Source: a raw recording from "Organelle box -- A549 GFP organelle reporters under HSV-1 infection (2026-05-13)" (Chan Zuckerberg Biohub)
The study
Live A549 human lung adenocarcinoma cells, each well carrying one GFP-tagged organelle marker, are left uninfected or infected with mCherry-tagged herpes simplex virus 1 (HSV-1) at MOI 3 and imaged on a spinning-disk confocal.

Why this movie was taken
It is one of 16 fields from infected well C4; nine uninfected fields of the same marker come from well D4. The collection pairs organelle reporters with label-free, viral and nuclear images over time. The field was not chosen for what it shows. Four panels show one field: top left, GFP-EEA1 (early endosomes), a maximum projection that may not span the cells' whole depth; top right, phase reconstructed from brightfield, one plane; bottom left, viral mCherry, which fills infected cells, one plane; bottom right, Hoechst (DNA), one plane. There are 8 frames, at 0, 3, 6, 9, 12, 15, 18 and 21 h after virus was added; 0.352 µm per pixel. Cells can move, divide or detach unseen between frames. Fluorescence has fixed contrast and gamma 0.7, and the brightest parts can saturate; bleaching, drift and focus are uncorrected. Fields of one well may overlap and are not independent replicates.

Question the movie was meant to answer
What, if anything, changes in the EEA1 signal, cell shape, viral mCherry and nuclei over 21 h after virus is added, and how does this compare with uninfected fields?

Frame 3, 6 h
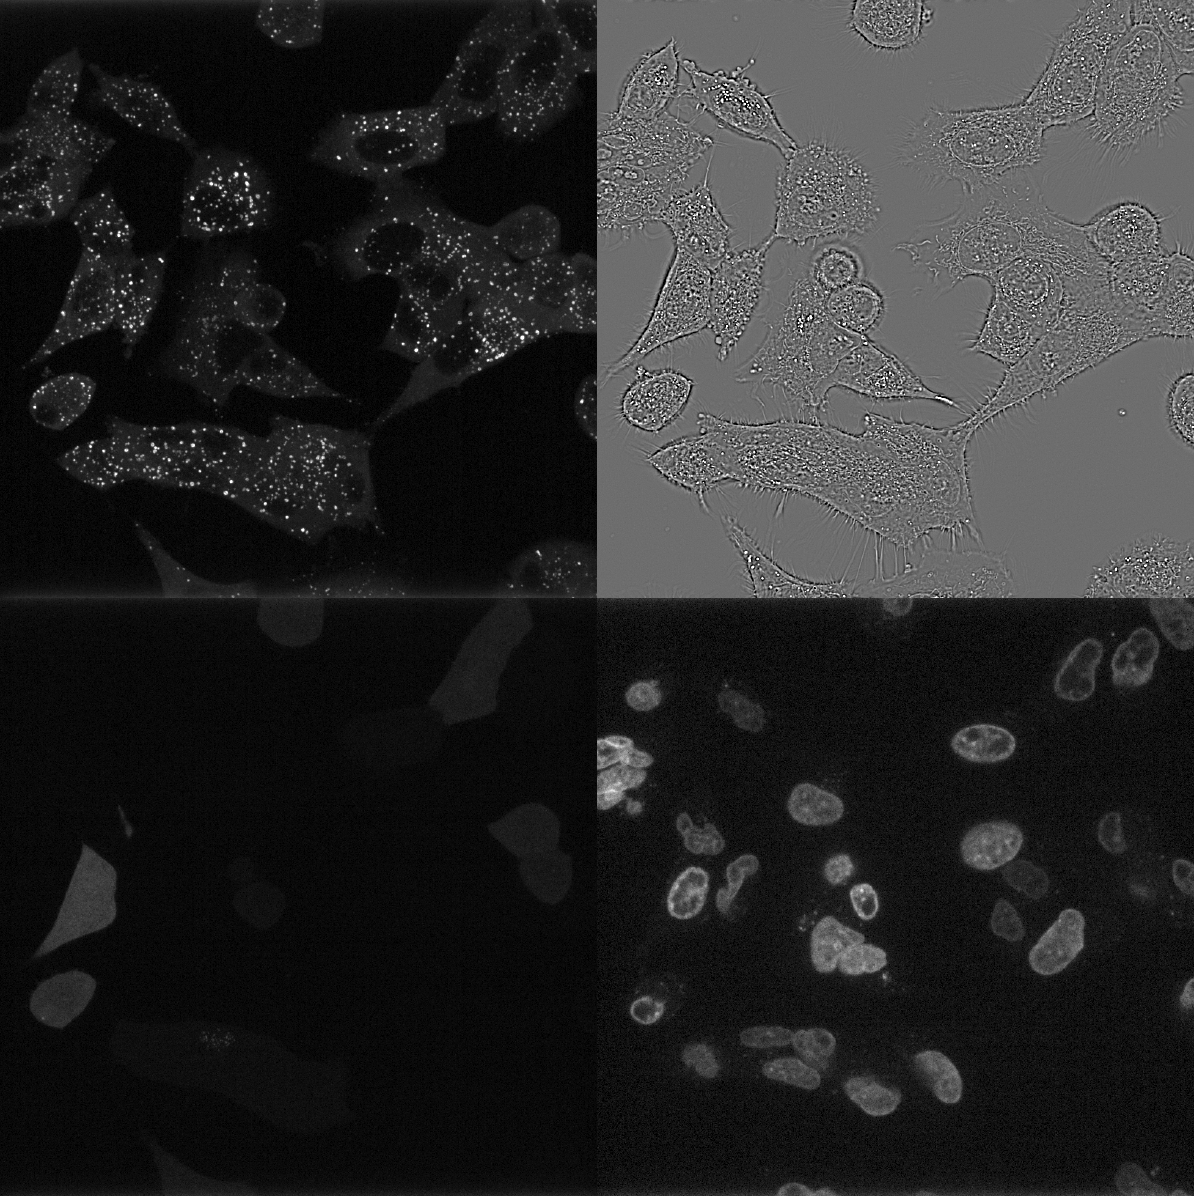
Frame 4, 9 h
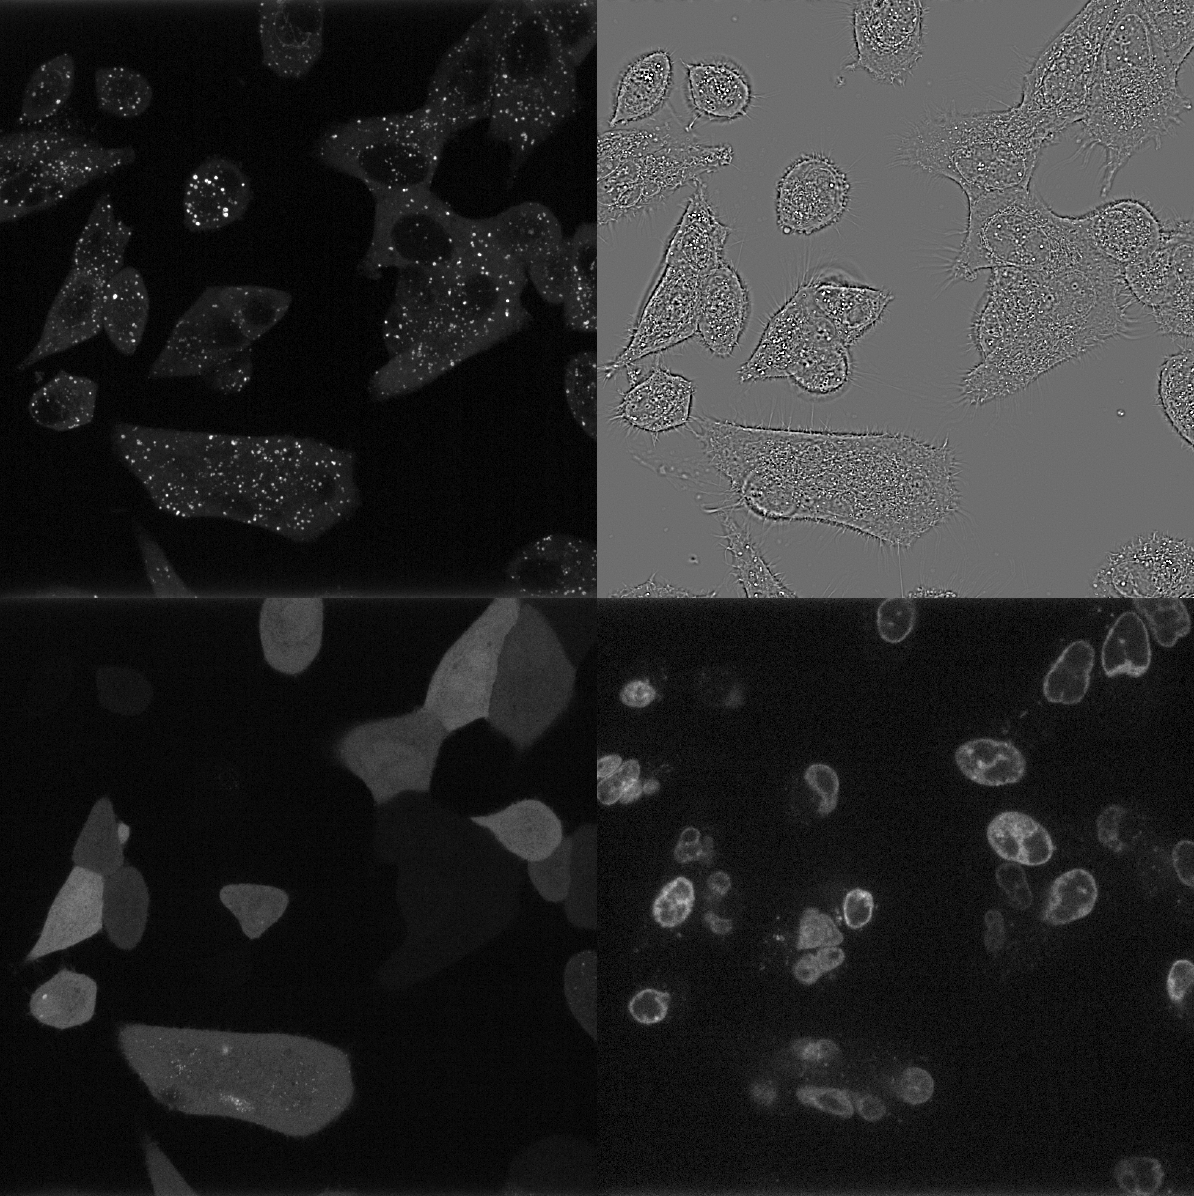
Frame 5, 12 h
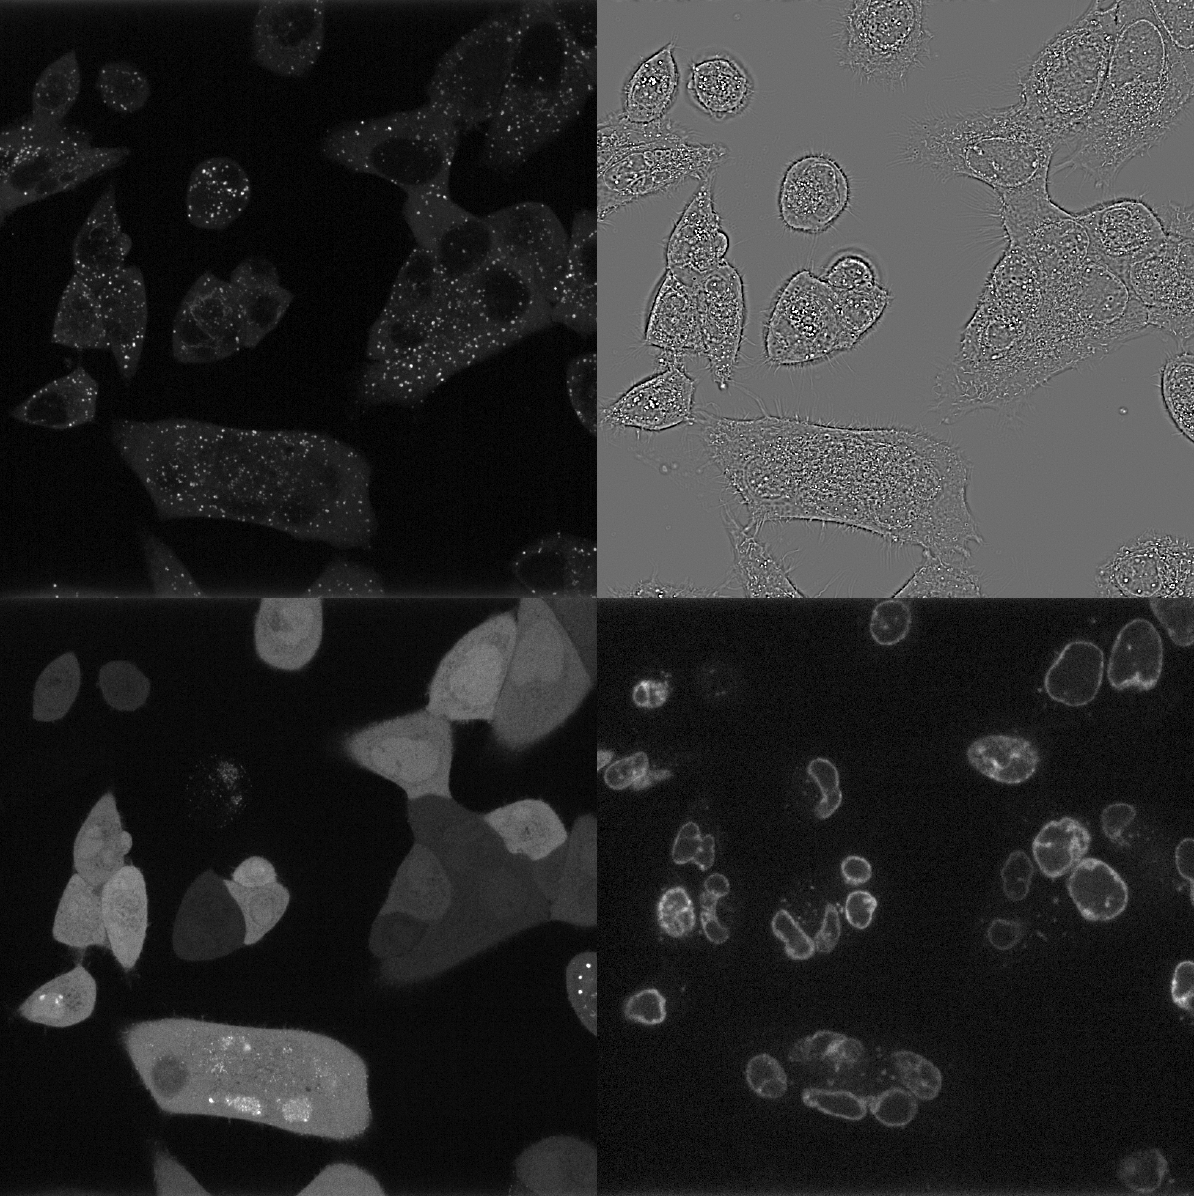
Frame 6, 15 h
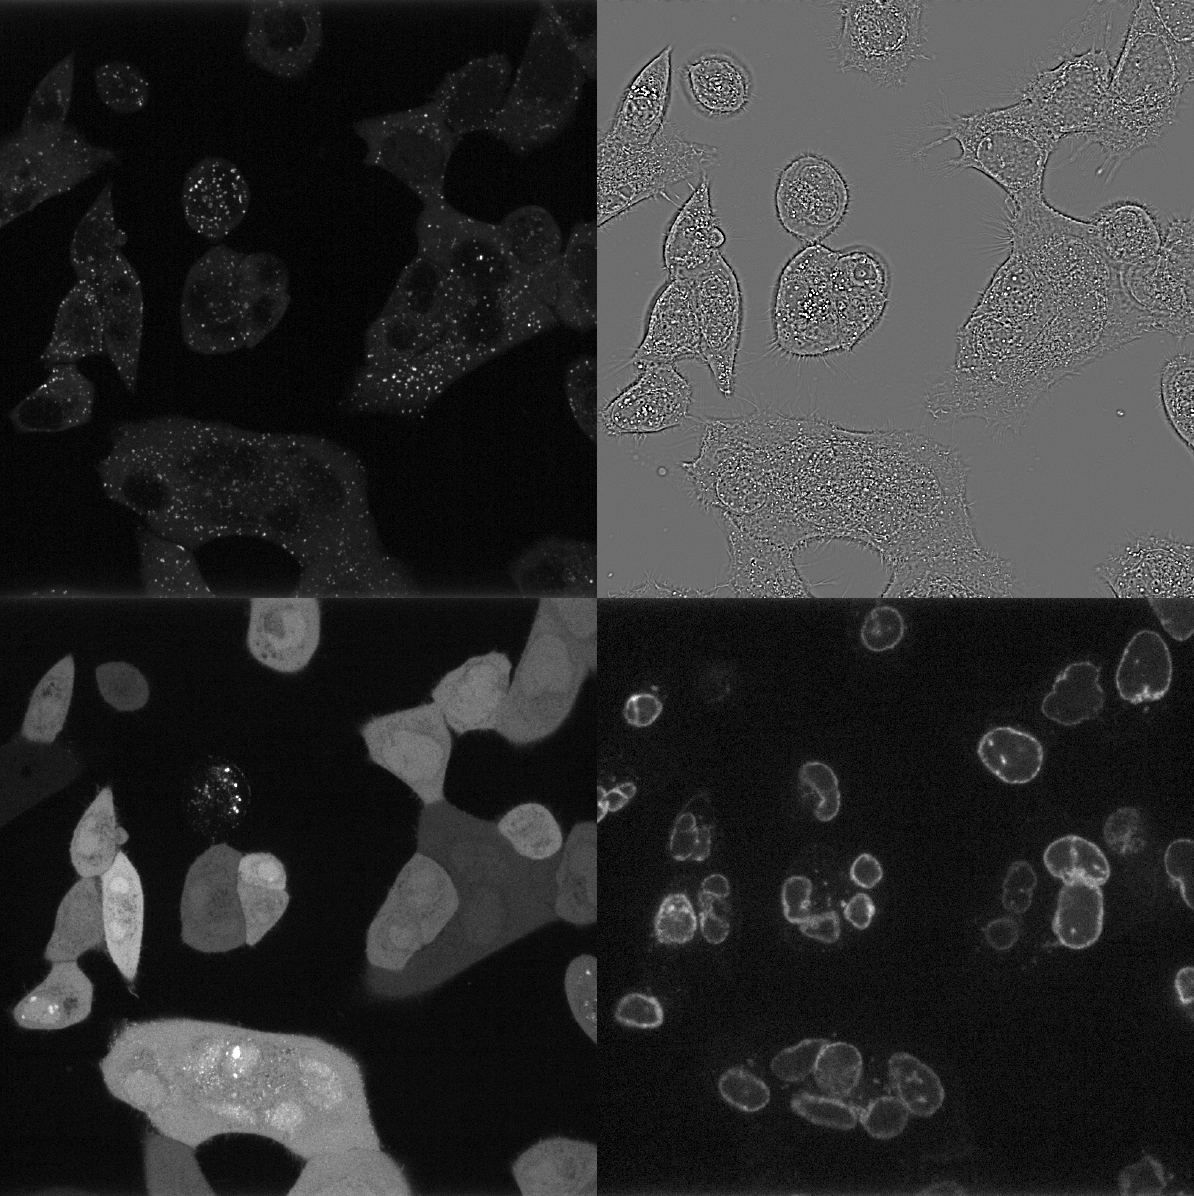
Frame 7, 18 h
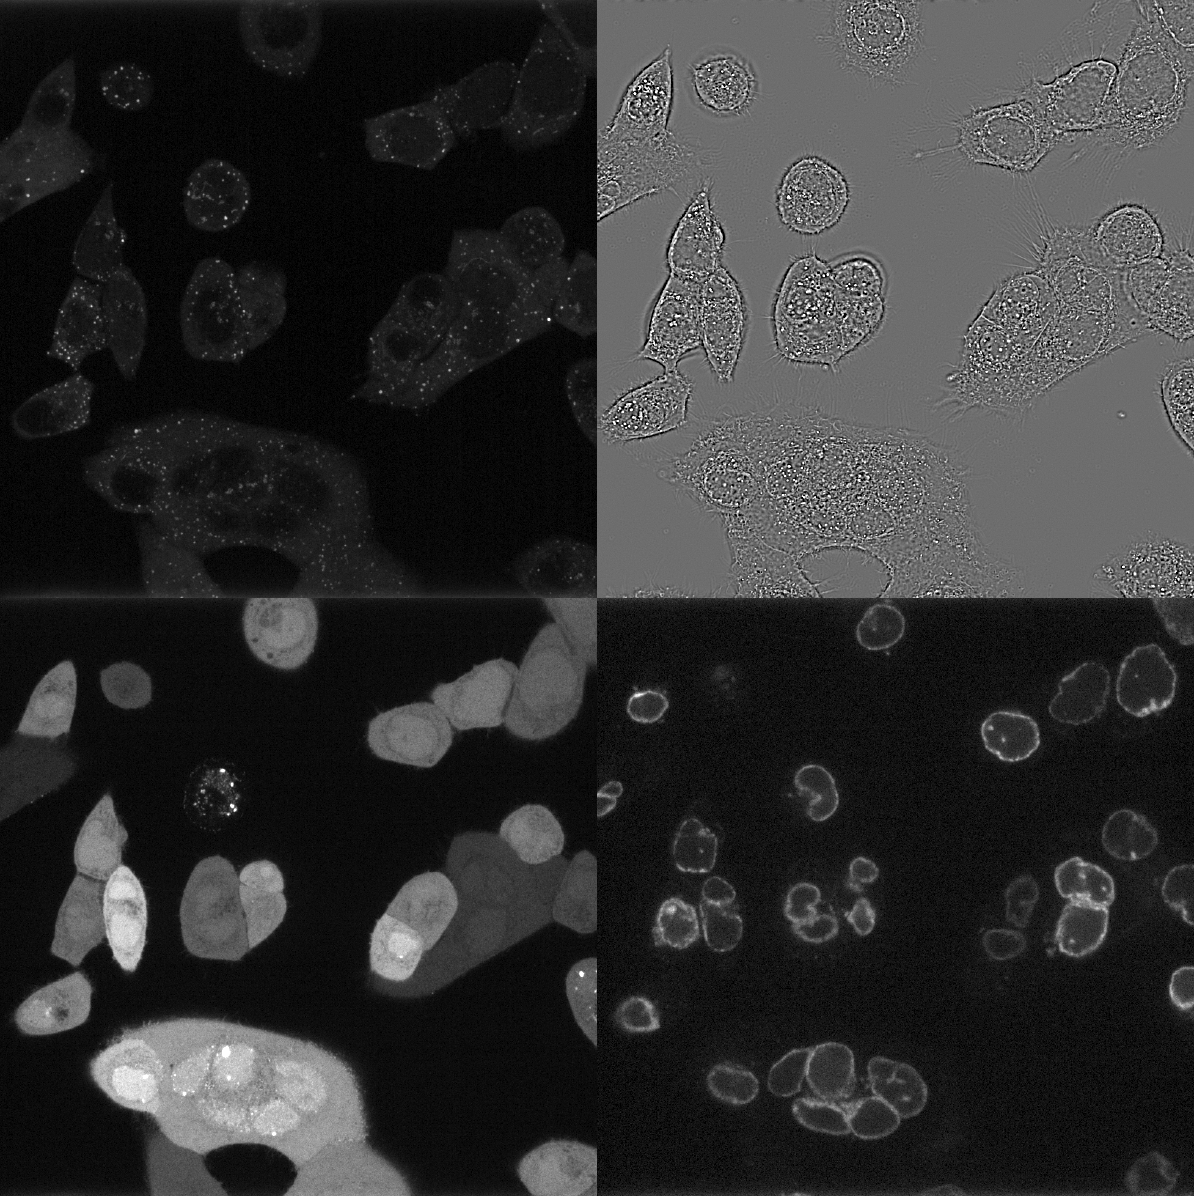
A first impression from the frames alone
A cell builds nuclear mCherry foci for 12 h without diffuse viral reporter fill. Seen: this cell has the coarsest EEA1 puncta at 6–9 h. From 9 h it gains mCherry foci that brighten to 21 h, mostly within a small nucleus with a Hoechst rim that later enlarges, while its cytoplasm stays near background. EEA1 puncta do not mark the foci and become finer, then sparse. Its neighbours fill diffusely. Known: HSV-1 forms nuclear replication compartments and displaces host chromatin. Inference: a stalled or unusual infection in which labelled protein assembles in the nucleus without the usual soluble pool. A dying cell, or labelled particles lying over the nucleus, remain possible.

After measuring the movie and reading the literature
A cell showing capsid-like, not cell-filling, viral red
One infected cell shows the virus's red label as specks in the nucleus and at the cell edge with almost no even fill; about a fifth of nuclei in the four infected fields examined carry bright specks too, nearly all on top of an even fill, so a second, particle-attached form of the label is likely but untested.

What is untested comes first: the record does not name the viral construct, nothing marks virus particles, and red is imaged in one plane. What the red specks are, and why this cell has them, is inference.

What is seen is clear. mCherry evenly fills most infected cells here, but in the rounded cell above the central group nuclear mCherry rises from 54 at 12 h to 125 at 21 h over a background of 11–13, while spot-free cytoplasm stays at 15–21. Filled neighbours reach 99–163 by 15 h. EEA1 does not coincide with the foci. The cell's EEA1 puncta are the coarsest sampled at 6–9 h, with the caution that GFP is a projection. The red panel is not a projection, so that cannot have made the nuclear foci.

Two details change the meaning. First, the foci are not purely nuclear. Fine specks in the Hoechst-hollow interior become clumps, joined by cytoplasmic specks and a dotted edge: 11–16 edge spots at 12–21 h, against none in the cell edges of two uninfected fields. Few lie beyond the outline, so release is not shown. The nuclear outline grows from 167 to 315 µm² between 9 and 21 h. This fits advancing infection better than a stalled one.

Second, foci are not unique. At 15 h, 21 of 106 interior nuclei in four infected fields have foci on top of fill, 76 have fill alone, and one, this cell, has foci without fill; uninfected nuclei have none (0 of 93). All infected fields are from one well. In C4_10 one dark cell beside a punctate neighbour carries specks at 9 h and then brightens itself.

The best explanation is a particle-attached form of the label beside a soluble one (about 70%), most simply from two viral genotypes (about 45%). The nearest known result is pseudorabies virus, where a red capsid fusion and a red filler give these two patterns in singly infected neurons (PMC3116869). HSV-1 with tagged VP26 makes nuclear flecks and aggregates (PMC3432071). Against two genotypes, foci and fill correlate positively (Spearman 0.55 to 0.32), which brighter texture or higher virus dose could also produce, and only one cell is extreme. One virus in an unusual cell state remains possible (about 30%).

What is left as new is modest: 'mCherry fills infected cells' fails for at least one cell here, so a fill-based score would miss an advanced infection. Plaque purification or sequencing of the stock, or capsid staining, would decide.

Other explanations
1. One virus, unusual cell state: a tagged protein usually with a soluble pool is here almost all recruited to assemblies. For: only 1 extreme cell, and positive fill–foci correlation. Against: 81 of 107 nuclei are filled without strong foci at 21 h. About 30%.
2. One genome encoding both labels, soluble one silenced or lost in the target. Not excluded; about 15%.
3. Stalled or abortive infection. Against: chromatin at the rim, nuclear outline growing 167 to 315 µm² from 9 to 21 h, cytoplasmic and edge specks. For: edge spots outside the outline are few (0, 4, 1, 7), release is not shown, and nuclear clumps could reflect poor capsid exit. As an overlay on the above, about 10%.
4. Dying cell or autofluorescence: 0 spot-positive nuclei in two uninfected fields; outline intact to 21 h. No death dye. Under 5%.
5. Label lying over the nucleus: the first signal follows the bent nuclear interior, though some 21 h clumps sit on or outside the rim. Under 5% for the whole pattern.
6. GFP bleed-through: no co-localisation. Under 1%.
7. Display or projection artefact: mCherry and Hoechst are single planes, not projections or averages, so projection cannot put red foci into the nucleus; a plane can miss fill or foci elsewhere in depth and blur can add signal. Fixed contrast and gamma exaggerate dim signal but were undone for measurement; downsizing limits spot size. Foci recur in all frames from 12 h. GFP is a maximum projection, so coarse EEA1 puncta could be overlaid smaller ones, notably in a rounding cell.

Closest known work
NEAREST: PMC3116869 (opened by passages): pseudorabies virus in rat neurons; one virus's mRFP-VP26 gives red nuclear puncta early and cytoplasmic puncta later, another's dTomato fills the cell, and singly infected neurons show one or the other. Same: both red patterns and their separation. Differs: other virus, tissue, deliberate mixture of known viruses. Left as new: only that a punctate pattern is present, unannounced, in an HSV-1 A549 dataset described as cell-filling.
PMC3432071 (opened by passages): HSV-1 with tagged VP26 makes small nuclear flecks and larger nuclear aggregates depending on tag, cell type and stage; incoming capsids seen at a neighbour's nuclear rim. Differs: known construct, no soluble reporter.
PMC4664988 (review, opened by passages): VP26 is the commonest capsid tag; an HSV-1 Brainbow insert recombined unexpectedly in 12% of clones. Makes mixed labels plausible; not this virus.
PMC7948757 (opened by passages): late HSV-1 infection brings rounding, nuclear indentation and early-endosome redistribution; other labels, fibroblasts.
PMC5977213 (opened, word search only, no match). PMC5977239, PMC2913958 (openings only): VP26-tagged viruses.

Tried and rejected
First masks mixed foci into cytoplasm and gave NaN in some shifted controls; replaced in a check. A check's frequencies included frame-edge detections: three 21 h 'spot-only' hits did not hold up, so a check, restricted to frame-interior nuclei, replaces it. An early reading that foci and fill are independent is withdrawn: a check gives a positive correlation and too few spot-only nuclei. The 15 h foci montage shows bright specks in all 22 detections, but several lie beside the Hoechst outline or belong to adjacent nuclei of one cell, so 'nuclear' is approximate. Field-overlap correlation was uninformative, so overlap between fields is not ruled out. The global spot list in a check picks up cell edges and was not used. A check's uninfected peak counts (49–65 per field) are relative-threshold noise; grey level never exceeds 48.

